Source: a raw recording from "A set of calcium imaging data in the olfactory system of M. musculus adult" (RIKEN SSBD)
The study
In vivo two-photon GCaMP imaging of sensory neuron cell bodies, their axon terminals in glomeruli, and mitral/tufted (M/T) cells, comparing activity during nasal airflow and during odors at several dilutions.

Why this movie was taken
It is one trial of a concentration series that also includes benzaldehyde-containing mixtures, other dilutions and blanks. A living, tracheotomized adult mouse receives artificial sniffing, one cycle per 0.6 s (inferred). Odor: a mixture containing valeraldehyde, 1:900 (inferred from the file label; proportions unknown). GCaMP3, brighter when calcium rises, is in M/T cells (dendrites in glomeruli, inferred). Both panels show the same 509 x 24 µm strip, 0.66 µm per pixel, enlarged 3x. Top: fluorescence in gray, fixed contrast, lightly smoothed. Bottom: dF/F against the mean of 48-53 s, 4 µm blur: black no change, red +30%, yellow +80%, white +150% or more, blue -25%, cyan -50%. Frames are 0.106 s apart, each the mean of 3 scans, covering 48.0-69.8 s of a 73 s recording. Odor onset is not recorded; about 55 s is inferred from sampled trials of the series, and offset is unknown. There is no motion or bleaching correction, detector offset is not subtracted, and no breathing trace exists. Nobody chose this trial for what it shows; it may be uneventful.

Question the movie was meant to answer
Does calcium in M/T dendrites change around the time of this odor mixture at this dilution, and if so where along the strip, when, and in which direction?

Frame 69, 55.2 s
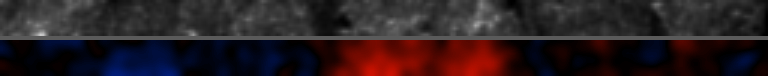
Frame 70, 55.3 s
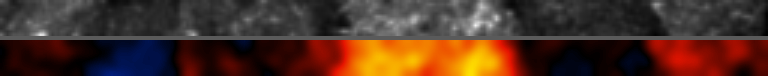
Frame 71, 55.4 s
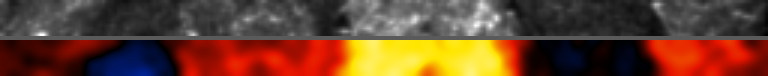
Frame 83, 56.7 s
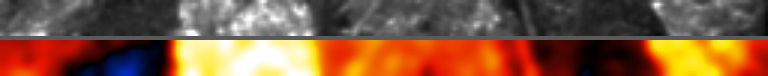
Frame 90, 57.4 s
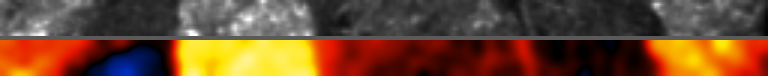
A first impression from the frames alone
The first-responding dendrites fall silent during the odor, then fire a second response that outlasts the first. Seen: GCaMP3 rises at 55.2 s, peaks near +120% at 55.8 s and is at baseline from about 58 s while the 115-210 µm group stays strong. From 62.4 s, just after that group and the far end collapse, it climbs again to about +105% and is still about +55% per sniff at 69.8 s. Known: sensitive glomeruli can adapt strongly at high concentration, and brief post-inhibitory rebound exists. Inference: more than 7 s of sniff-paced activity is too long for a simple rebound. Lingering odor reaching a sensitive glomerulus as concentration falls through its working range would fit (block or adaptation at high dose, excitation at low dose). Release from lateral inhibition by the strongly active 115-210 µm neighbors, or prolonged network excitation, are alternatives. The second response would then report odor clearance, not odor presence.

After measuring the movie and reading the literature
Odor-quieted glomerulus fires again after odor ends
In one trial in one mouse, a group of smell-centre output dendrites responded as an odor arrived, returned to resting level while neighbours stayed active, then gave a second, sniff-paced and longer response around the time the odor seemed to leave; a similar drop and rebound is already published for other odors, and the cause was not tested here.

The causal tests are missing: no odor trace, stimulus times, sensory-terminal imaging or repeats, and one mouse. What follows separates what is seen from what is guessed.

Seen. In the 1:900 valeraldehyde trial, dendrites at 232-325 µm (D) reach +1.22 at 55.8 s, average +0.04 from 58 to 61.5 s while neighbour C holds +0.94, then climb to +1.09 at 63.9 s and are still +0.55 at the end of the clip. All 30 of 30 sub-blocks of D do this, in the same spatial pattern (interior correlation 0.91), with at most 1 pixel of motion. The blank shows at most +0.09 in D. D returns to its pre-odor, sniff-modulated level and is not silent, and it leads by one frame at most.

Counts. D shows an onset peak and re-activation after the presumed offset in 4 of 4 odor trials, falls to or below baseline during odor in 3 of 4, and has a second integral above the first in 1 of 4, this one.

Reading. The level of D during odor falls with nominal dose across the four trials (+0.28, +0.04, -0.06, -0.09), and at Val 1:100 neighbour C sags and then gives its own sniff-locked second wave. This fits sensory neurons blocked or deeply adapted at high dose and re-excited as odor clears; I put it at about 50%. Sniff-locked activity for over 7 s suggests continuing drive.

Against it. Under one criterion the re-rise does not order by dose: 63.2, 62.3, 62.3 and 63.5 s from 1:2700 to 1:100. Second-response size is not monotonic either (0.41, 0.89, 0.21, 0.11). In Bz 1:2700 D is never silenced, dips, then has a second wave. C in Bz 1:300 has none. The mixtures have unknown proportions, so cross-mixture dose order is nominal. Release from lateral inhibition may contribute, though C and D are anticorrelated after offset in only 1 of 4 odor trials. A valve event is not excluded; two trials re-rise at the same time.

Known. PMC11633753 already reports the most sensitive glomerulus adapting to or below baseline at strong dose and rebounding after the stimulus, with delay growing with strength, and traces the adaptation to the sensory neurons. What is left is a sniff-resolved single-trial case with an unusually large second response. The likely source paper could not be read.

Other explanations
1. Post-block rebound in sensory neurons without lingering odor (about 17%). For: offset-linked, and published after block. Against: over 7 s, sniff-locked, decay about 10 s. Not separable here.

2. Release from lateral inhibition by C/F (about 15%). For: D rises about 0.6 s after C collapses in Val 1:900; D stays low where C stays high in Val 1:100 and Bz 1:300. Against: post-offset C-D correlation is -0.83 in 1 of 4 odor trials and +0.33, +0.20, +0.03 in the others; C and D are co-active at every odor onset and through Bz 1:2700; release alone supplies no drive. It may contribute.

3. Second valve opening or contaminated flush air (about 12%). For: stimulus times unrecorded; Val 1:900 and Bz 1:300 re-rise at the same time, 62.3 s; Bz 1:2700 dips, then has a late wave. Against: the other two trials differ by about 1 s, and C and F fall while D rises in Val 1:900. Not excluded.

4. Network persistent activity or afterimage (about 5%). Against: strong sniff locking. Not excluded.

5. Motion, focus, bleaching or display artefact (1% or less): checks.

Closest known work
Nearest: PMC11633753 (opened; Sci Adv 2024, "Perceptual constancy for an odor is acquired through changes in primary sensory neurons"). Same: two-photon calcium in mouse M/T dendrites of the most sensitive ("primary") glomerulus; first to activate at weak doses; sustained at weak and rapidly adapting, often below baseline, at strong doses; a rebound after the stimulus (1.35 dF/F, N = 9) whose delay grows with strength. The rapid adaptation is also in sensory terminals, survives GABA-B/D2 block, and is modelled as depolarizing block. Differs: ethyl tiglate and hexyl acetate, GCaMP6f. Left as new here: a sniff-resolved second response with the larger integral (1 of 4 odor trials), a second wave in a neighbour at a higher dose (1 trial), and a second wave without prior silencing (1 trial). I read passages, not the whole paper, so these may be there too.

PMC11908152 (passages opened): nearly half of awake-mouse M/T glomeruli are non-monotonic with concentration, more so when sensitive; explained there by bulb inhibition. No post-offset wave in the passages read.

PMC3578271 (passages opened): juxtaglomerular neurons with transient OFF responses whose latency tracks stimulus duration.

PMC6397952 (passages opened): M/T cells sensitive to concentration steps; nearly all fire less to downward steps.

PMC7198493 (passages opened): sensory neurons silenced by sustained depolarization, mainly in OMP knockouts.

PMC8059884 (passages opened): diverse glutamate time courses onto M/T cells, including slow decay after offset.

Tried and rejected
Drift, duplicate frames, saturation: rejected. C-D anticorrelation as proof of lateral release: 1 of 4 odor trials. Dose-ordered re-rise latency: holds in the single valeraldehyde pair, fails across four under one criterion; the 64.7 s value for Bz 1:2700 from a check was inflated by its reference window. The a check criterion (+0.05 over nadir) also fires on noise for C and F in the blank, so I use it only for D, where the blank gives none. Light from C into D: the mid-odor signal falls from 0.90 at 195 µm to 0.02 at 261 µm, so C cannot create D's second response, when C itself is low; it may create D's small residual and its 105-degree sniff-phase advance during odor, which I do not interpret. Onset order is limited by the 0.106 s frame.

Processing: frames average 3 scans (0.106 s), so order within a frame and fast spiking are lost; the 4 µm blur mixes borders only; dF/F with offset not subtracted understates size. None of these could make a region rise, fall and rise again while neighbours do otherwise. The 48.0-69.8 s excerpt does hide the end of the second response.

